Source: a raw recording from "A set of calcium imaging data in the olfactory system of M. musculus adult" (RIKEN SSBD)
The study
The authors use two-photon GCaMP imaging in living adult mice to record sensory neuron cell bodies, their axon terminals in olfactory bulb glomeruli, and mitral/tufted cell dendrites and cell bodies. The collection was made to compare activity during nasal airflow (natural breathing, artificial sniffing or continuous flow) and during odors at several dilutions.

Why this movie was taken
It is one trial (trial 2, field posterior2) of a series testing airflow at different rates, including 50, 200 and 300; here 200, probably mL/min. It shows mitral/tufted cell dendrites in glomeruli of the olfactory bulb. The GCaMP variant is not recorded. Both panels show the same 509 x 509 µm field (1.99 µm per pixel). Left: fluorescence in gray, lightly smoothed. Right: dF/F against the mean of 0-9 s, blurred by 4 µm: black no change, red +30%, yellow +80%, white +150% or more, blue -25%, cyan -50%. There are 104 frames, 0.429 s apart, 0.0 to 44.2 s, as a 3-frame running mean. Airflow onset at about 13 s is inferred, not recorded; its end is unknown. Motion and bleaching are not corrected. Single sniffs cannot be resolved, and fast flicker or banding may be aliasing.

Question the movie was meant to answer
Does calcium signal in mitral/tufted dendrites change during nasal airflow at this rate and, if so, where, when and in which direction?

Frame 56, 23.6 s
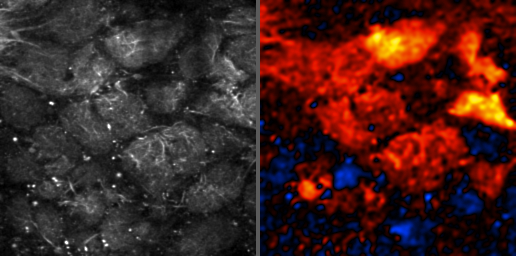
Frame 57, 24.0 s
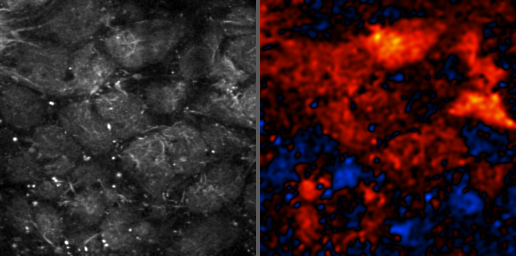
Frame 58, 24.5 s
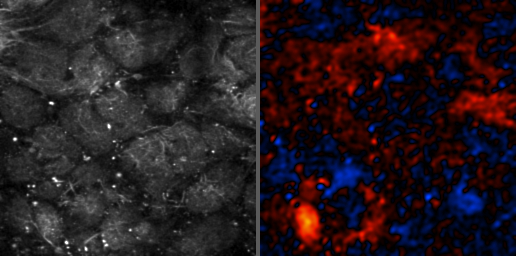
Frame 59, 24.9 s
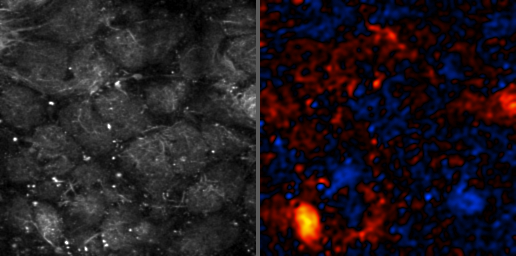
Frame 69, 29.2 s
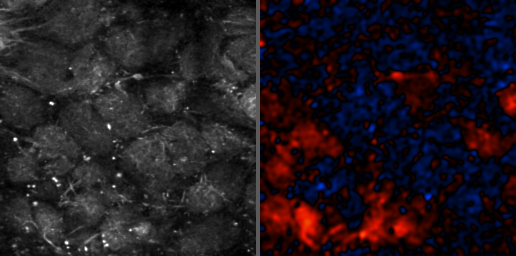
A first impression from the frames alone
A glomerulus excited when the drive ends, not when it begins. Frames: mitral/tufted dendrites here sit about 10% below their mean while neighbours are active. They rise as one tuft from 24.0 s as the other tufts collapse, reach about +60% near 25.5 s, and return near baseline by 33.9 s. The rise stays inside one border and also shows in raw fluorescence, which argues against a uniform focus shift. The earlier notes record the same timing in three other trials at this rate. Established: rebound after inhibition and return of sensory drive can both give off-responses. Inference: its size and slow fall suggest renewed activity rather than simple return to baseline. A glomerular off-response to airflow offset is not covered by the background.

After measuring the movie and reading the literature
A glomerulus that fires when airflow apparently stops
In six of six recordings from one mouse brain field, one small cluster of nerve-cell branches lit up when nasal airflow apparently stopped, after staying dim in the four recordings with stronger flow but already brightening earlier in the two with weak flow.

The cause is untested: no recording varies flow duration, omits flow, or logs valve or breathing, so even offset as the trigger is inferred from the collapse of other tufts. What is seen is one tuft in one field of one mouse, in six movies.

In 6 of 6 movies this tuft of mitral/tufted dendrites brightens near 24 s. In the main movie it is about 11% below baseline during flow, half-risen at 24.3 s, and reaches about +61% at 25.3 s (right-panel estimates). The ROI step is +0.89 to +1.29, against at most 0.12 in the same measure before flow. Neighbours rise too, more weakly and slowly.

The first reader's 'not when it begins' holds in 4 of 4 movies at 200 and 300, where only suppression precedes the rise. It fails in 2 of 2 at 50: the tuft starts up at about 17 s, as the driven tufts fade, reaches +53 to +69%, then steps again by about the same amount (left-panel units). The same dendrites carry both parts (r about 0.8).

An inverse relation to the population suggests suppression that grows with flow and lifts with it. Measurements against a simple version: at 50, no distant tile of 240 falls by more than 0.25 at the step (106-152 do at 200/300), and the tuft is above baseline beforehand, so neither neighbour release nor plain rebound suffices. One driven tuft keeps a residual +13 to +22% at 50. Flow may still suppress this glomerulus through its own sensory input or unseen cells, or flow end may bring new excitation. The data do not choose.

Could processing have made it? The rise is in raw fluorescence and inside one border, and repeats with similar texture. The 3-frame mean blurs onset by about a second (the measured rise is at that limit) but cannot create a response lasting many seconds. The 0-9 s baseline sets the zero but not the raw rise. Gamma inversion and unknown black level affect size, not presence. Mean shift changes by 0.13 px or less across offset in five movies; some bright spots varied, so focus is not perfectly controlled.

Nearest known result opened: PMC13066794, odour OFF responses in mouse M/T glomerular dendrites, including rebound after suppression. PMC3578271 adds OFF juxtaglomerular neurons, and PMC8059884 makes reduced sensory input a serious source of suppression. Left as new is only airflow as the stimulus and the rate-dependent activity before the step, in this tuft. The likely source paper and PMC6596515 were not readable, so absence from print is not shown. Varying flow duration while imaging sensory axons here would decide most.

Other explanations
1. Direct new excitation at flow end (lingering ambient odour, pressure or temperature change, a breath): about 28%. For: the step is similar across rates and occurs at 50 without any imaged fall and from an already raised level. Against: nothing measured excludes or specifically supports a source.
2. Delayed response at a fixed time from onset: about 9%. For: apparent duration is the same in all six movies, so it cannot be excluded. Against: at 200/300 the step coincides with population collapse, and at 50 other suppressed tiles change at the same moment.
3. Motion, focus or processing: about 2%. Against: raw rise, small shift at offset, one border, 6 of 6, same texture (r 0.65-0.96). For: some bright spots varied and no axial channel exists.
4. Plain return of resting drive: about 1%. Against: overshoot of 52-92% above the pre-flow level (right panel), decaying in seconds.

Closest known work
PMC13066794 (passages opened), nearest: mouse M/T glomerular dendrites show odour OFF responses anticorrelated with ON responses, including rebound after suppression, with release from inhibition suggested. What is left as new: the stimulus is airflow, and in this one tuft activity before the offset step is negative at 200/300 and positive at 50.
PMC3578271 (passages opened): juxtaglomerular OFF neurons whose latency follows odour duration; interneurons, odour.
PMC6397952 (passages opened): M/T units signal concentration decreases; spikes, odour.
PMC8059884 (passages opened): M/T suppression nearly always matched by reduced glutamate input; supports inherited suppression over lateral inhibition; odour.
PMC11908152 (passages opened): glomeruli non-monotonic with odour concentration, explained by inhibition; resembles the 50 versus 200/300 change; odour.
PMC3610170 (passages opened): sniff bursts can produce apparent offset responses; a caution here.
PMC12506969 (passages opened): airflow-rate-graded interneuron calcium; no offset response in the passages read.
PMC13116878 (passages opened): airflow contributes to basal glomerular activity; no offset response in the passages read.
PMC5719977 (passages opened): background odours; no OFF result in the passages read.
PMC3027679: my words gave no match. PMC6596515: unavailable, unread.

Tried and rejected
'Excited only at the end': rejected at rate 50, 2 of 2. Fall of imaged neighbours as the whole cause: rejected at 50 (0 of 240 distant tiles falls by more than 0.25). My earlier wording that all measured driven neighbours were silent at 50: withdrawn, two of three are at baseline and one keeps +13 to +22%. Focus or motion: unlikely, but bright spots are only a partial control. Chance fluctuation: rejected by the pre-flow null. Half-rise later at higher rate (23.8-23.9, 24.2-24.4, 24.6 s): no claim, n is 2, 3, 1 and starting levels differ. Rise speed: no claim, the 10-90% rise (1.2-1.3 s) is about the width of the 3-frame mean. First reader's three other trials at 200: two checked, both agree.

